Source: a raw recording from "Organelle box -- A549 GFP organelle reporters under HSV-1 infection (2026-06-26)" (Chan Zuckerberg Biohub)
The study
Live A549 human lung adenocarcinoma cells, each well carrying one GFP-tagged organelle marker, are left uninfected or infected with mCherry-tagged herpes simplex virus 1 at MOI 3 and imaged on a spinning-disk confocal.

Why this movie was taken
It is one field of the uninfected control for the SLC3A2 marker (9 control fields, 32 infected); fields of one well may overlap and are not independent replicates. Nobody chose it for what it shows. Top left: GFP-tagged SLC3A2, a plasma membrane marker, as a maximum projection that may not span the cells' whole depth. Top right: label-free phase, one plane. Bottom left: the virus's mCherry channel, one plane; no virus was added here. Bottom right: Hoechst (DNA), one plane. Seven frames at 0, 3, 6, 9, 12, 15 and 18 h, timed from when virus was added to the infected wells; 0.352 µm per pixel. Cells can move, divide or detach unseen between frames. Fluorescence is shown with gamma 0.7 and fixed contrast, and bright parts can saturate; bleaching, drift and focus are not corrected.

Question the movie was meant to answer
Without virus, what do the membrane marker, cell shape, cell number and nuclei do over 18 h, as a baseline for the infected wells?

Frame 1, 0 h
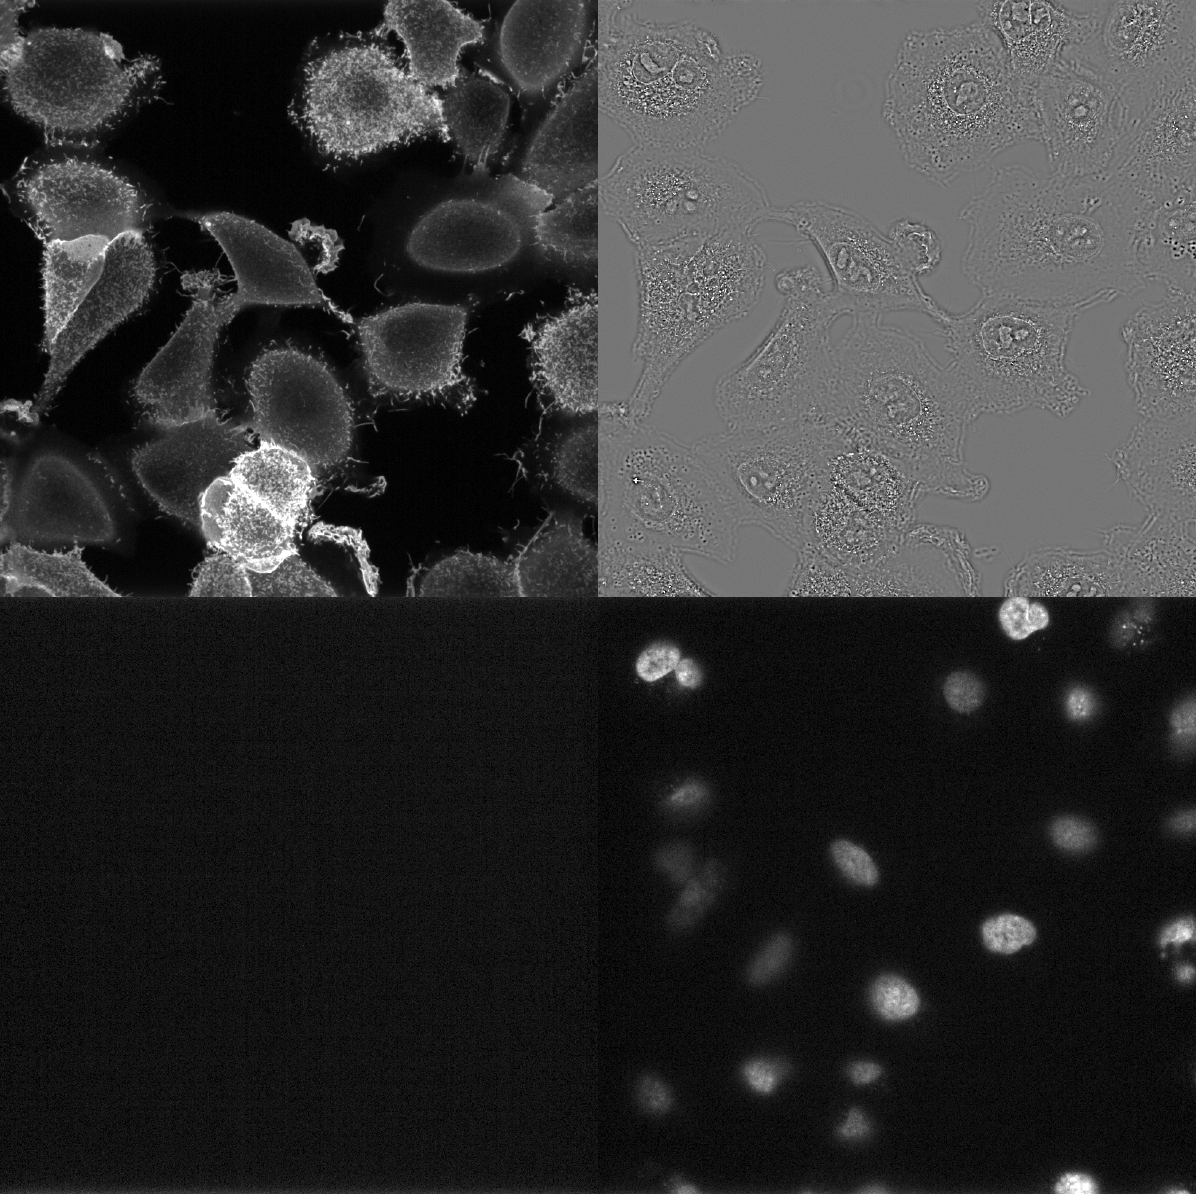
These are A549 lung adenocarcinoma cells, and the GFP marks SLC3A2 (CD98 heavy chain). This single-pass glycoprotein is known from other work to pair with light chains such as LAT1 and xCT, carrying them to the plasma membrane for amino acid exchange, and to bind integrins, supporting adhesion and growth signalling [PMC10562705]. HSV-1 could disturb membrane traffic, adhesion and shape; this well shows what the cells do without it.

The culture starts subconfluent, with about twenty-five nuclei, counting those cut by the edges, and open substrate between cells. Most cells are well spread: phase shows thin lamellae reaching well beyond the marker-outlined cell bodies, probably because the projection misses the lowest membrane. SLC3A2 lies at the surface, picking out short microvilli-like projections, fine peripheral fibres and curled, ruffle-like folds where membrane is stacked. Two small, rounded cells pressed together are brightest, with a strong line at their contact and a compact nucleus each. They are probably recent daughters, their membrane folded into a small area, although higher expression could contribute. Dimmer, smoother neighbours show how varied the marker is before any treatment.

Nuclei are mostly smooth ovals, but one cell near a corner has a large and a small nucleus, and nuclei at the upper and right edges are cleft or lobed, perhaps from earlier faulty divisions. The mCherry channel is empty, as expected without virus.

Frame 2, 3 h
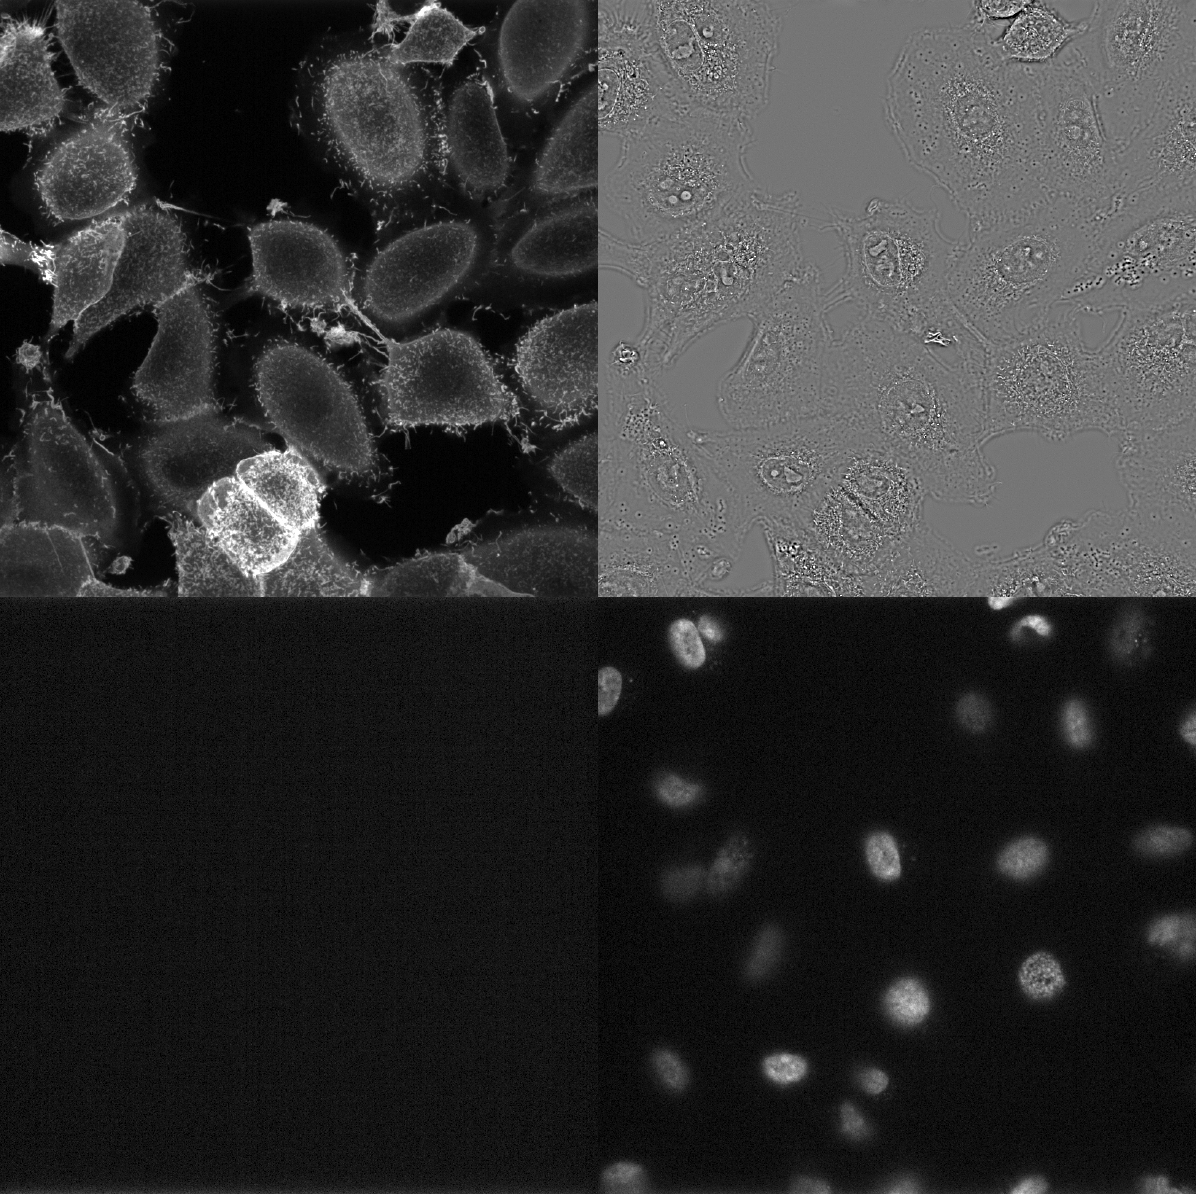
Untreated cells keep crawling and remodelling their surfaces, and one has probably divided. At the upper edge, a flat cell with a large, bright, cleft nucleus has given way to two compact, phase-bright cells, one with a small crescent-shaped nucleus and the other cut by the edge. They are probably its daughters before respreading, though mitosis fell between frames. The angular central cell is now more compact, joined to its neighbour by thin SLC3A2-positive strands, probably retraction fibres or membrane tethers. The large curled folds beside it and near the bright pair have gone, leaving smaller clumps, so these are changeable structures. The broad upper cell carries fewer surface projections while its lamella stays wide, though the projection depth could affect this.

One cell right of centre is probably entering prophase: its chromatin has turned coarsely grainy and its nucleoli, clear at 0 h, are no longer distinct in phase, yet it remains flat.

The bright pair stays compact and joined, so my idea of recent daughters now looks less certain; slow respreading on top of neighbours, or high expression, would also fit. The large-and-small-nucleus cell has moved with both nuclei intact. Left of centre, phase resolves several nuclear lobes in one flat cell. Nuclear number rises only slightly, and mCherry stays empty.

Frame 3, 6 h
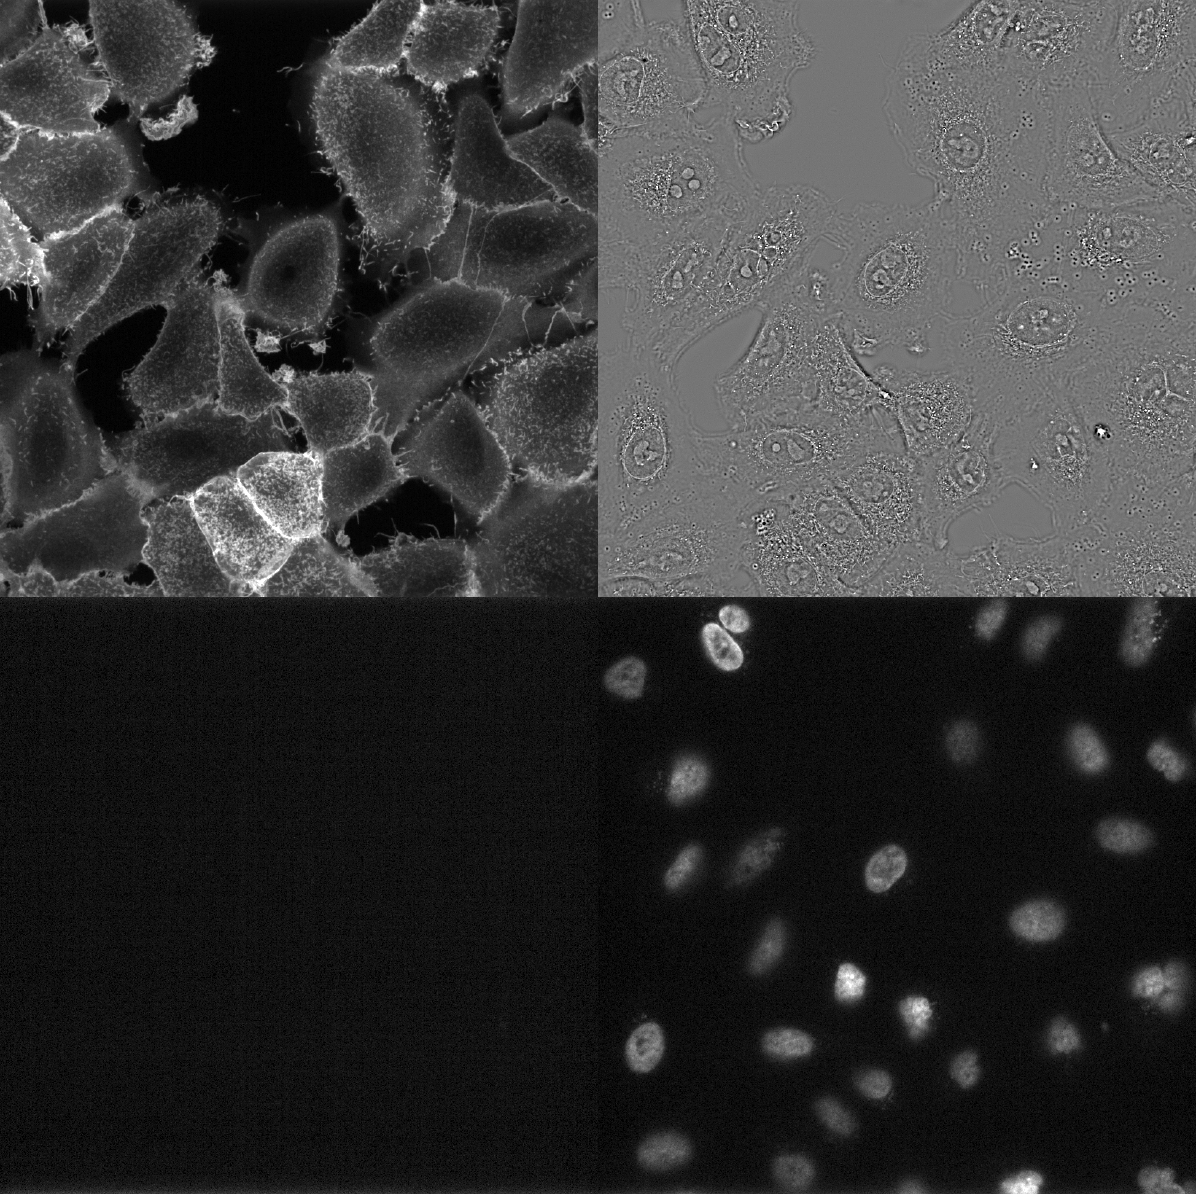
The culture is proliferating: two cells below centre have probably each divided since 3 h. The grainy-chromatin cell and its neighbour, which had a large bright nucleus, are gone, and four smaller cells occupy their area. Their nuclei are small and some are lobed, as expected in early G1. This supports the prophase reading, although mitosis itself fell between frames and the pairings are inferred. The pair nearer the centre shares a dark line in phase, perhaps a late division contact. All four have already flattened, so respreading can take under 3 h.

The bright pair is now broader and more polygonal but still brightest, so slow respreading plus high SLC3A2 expression fits better than membrane folding alone. Two compact cells at the upper edge have also spread.

As cells spread and meet, SLC3A2 forms more continuous lines along their contacts, probably two apposed or overlapping membranes, and open substrate shrinks. A changed focal depth could add to the wider outlines. mCherry remains empty.

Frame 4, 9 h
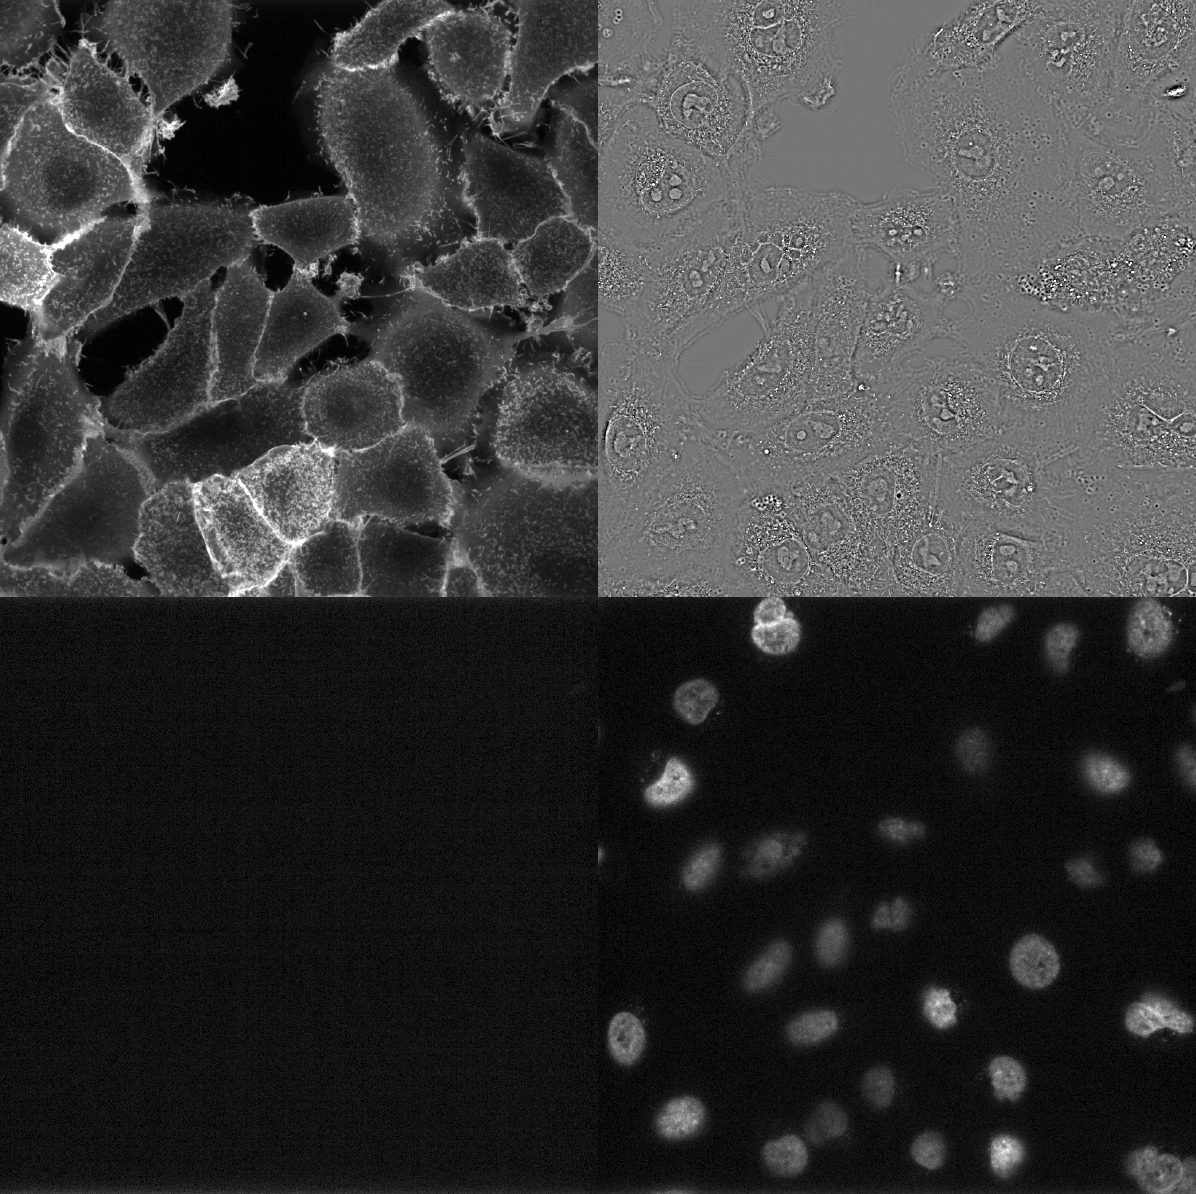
The culture keeps proliferating: two more cells have probably divided since 6 h. Where the isolated central cell had one smooth oval nucleus, two smaller cells now sit, each with a small, dim, lobed nucleus. To their right, two cells replace another single one, and both hold the coarse granules that crowded that area in phase, supporting shared parentage. Both divisions are inferred, since mitosis fell between frames. These daughters are already flat and polygonal, fitting rapid respreading. Their SLC3A2 outlines look stronger than their presumed parents', probably because of shape and membrane packing more than new synthesis.

One earlier daughter nucleus, lobed at 6 h, is probably now a smoother oval, while its presumed sister remains lobed, so nuclear reshaping appears uneven. The large-and-small nuclei now press together without separating into two cells.

Division, spreading and migration close much of the lower gap and narrow others, extending the SLC3A2-lined contacts. The bright pair has dimmed further, and a compact cell entering at the left edge now slightly exceeds it, so high marker signal is not unique to the pair. The pair still far outshines its immediate neighbours, which fits high expression as one contributor. mCherry stays empty.

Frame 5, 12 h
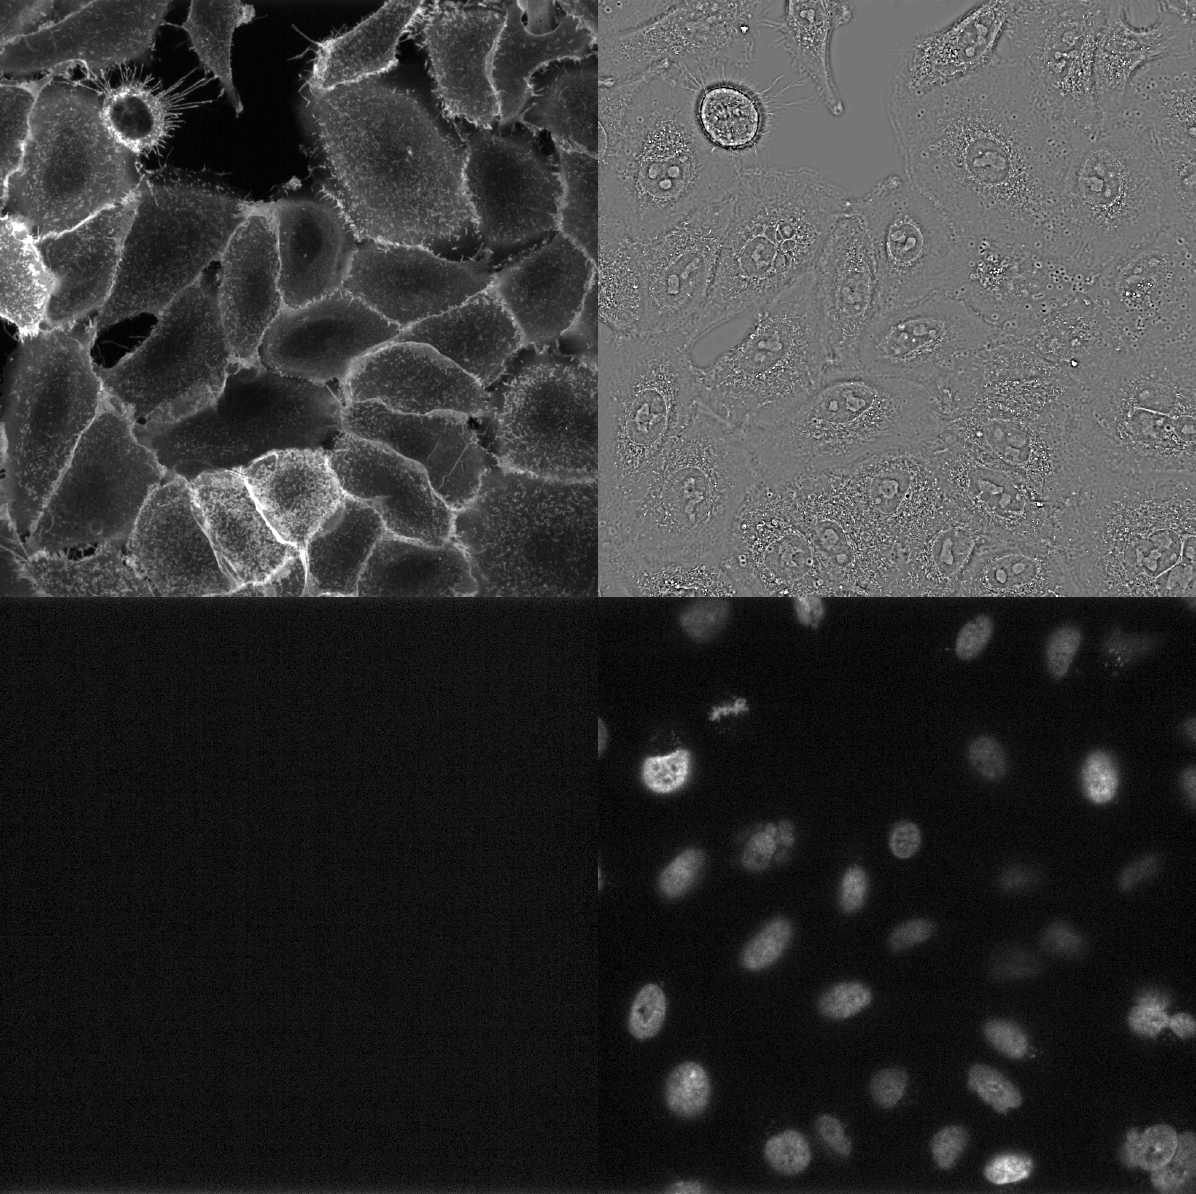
The culture has now been caught in mitosis. Beside the upper gap, the previously flat cell has rounded up and aligned its condensed chromosomes in a metaphase-like plate. SLC3A2 outlines its retracted body and long radiating fibres, probably retraction fibres. In other adherent cells these keep mitotic cells attached and help guide respreading. The strong rim probably reflects membrane packed into a rounder shape.

Right of centre, two smaller cells have replaced the broad cell with a large round nucleus, so it probably divided too. Their nuclei are faint, perhaps because they lie outside the single Hoechst plane.

The central daughters' lobed nuclei have become smooth and rounded or oval, supporting post-mitotic reshaping, while the granule-bearing daughters have moved apart.

Spreading and migration close the small central gaps, extending SLC3A2-lined contacts, though the upper gap persists. The bright pair stays dimmer than the compact cell at the left edge, whose lead has widened, so shape may matter alongside expression. mCherry stays empty.

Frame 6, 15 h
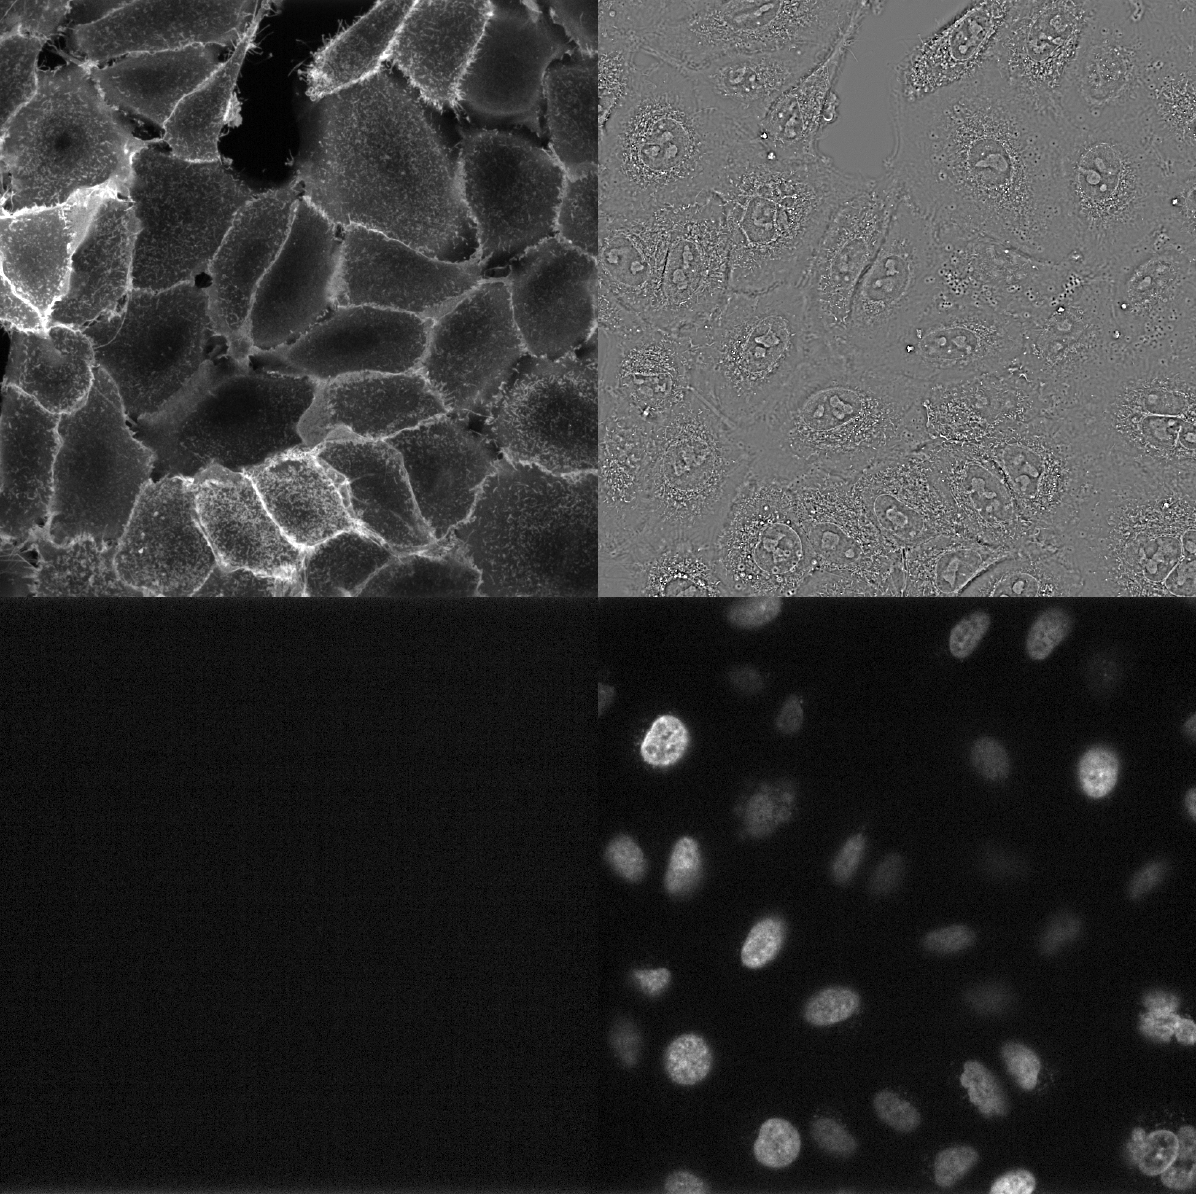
The culture completes the mitosis caught at 12 h and keeps dividing. Where the metaphase cell stood, two flattened cells with small, dim nuclei probably represent its daughters, though the slender one could instead be the slender neighbour seen at 12 h, since anaphase fell between frames. The round body and radiating SLC3A2-positive fibres have gone, so the cell left mitosis and respread within 3 h. At the left margin, a small cell with a wedge-shaped nucleus and a neighbour with a dim one probably replace a single broad cell, suggesting another division.

The bright left-edge cell has spread further into view. Its body dims while its rims and an overlapping sheet stay bright, supporting membrane packing as one contributor to marker intensity. Near the centre, one of the 9 h daughters and the narrow older neighbour it already touched at 12 h elongate together and lengthen their shared SLC3A2-lined border, so lasting contacts need not mark sisters.

Spreading nearly closes the gap left of centre and narrows the upper one, making the layer almost confluent. Several multilobed nuclei persist in flat, attached cells, so abnormal nuclei belong to this uninfected baseline. mCherry stays empty.

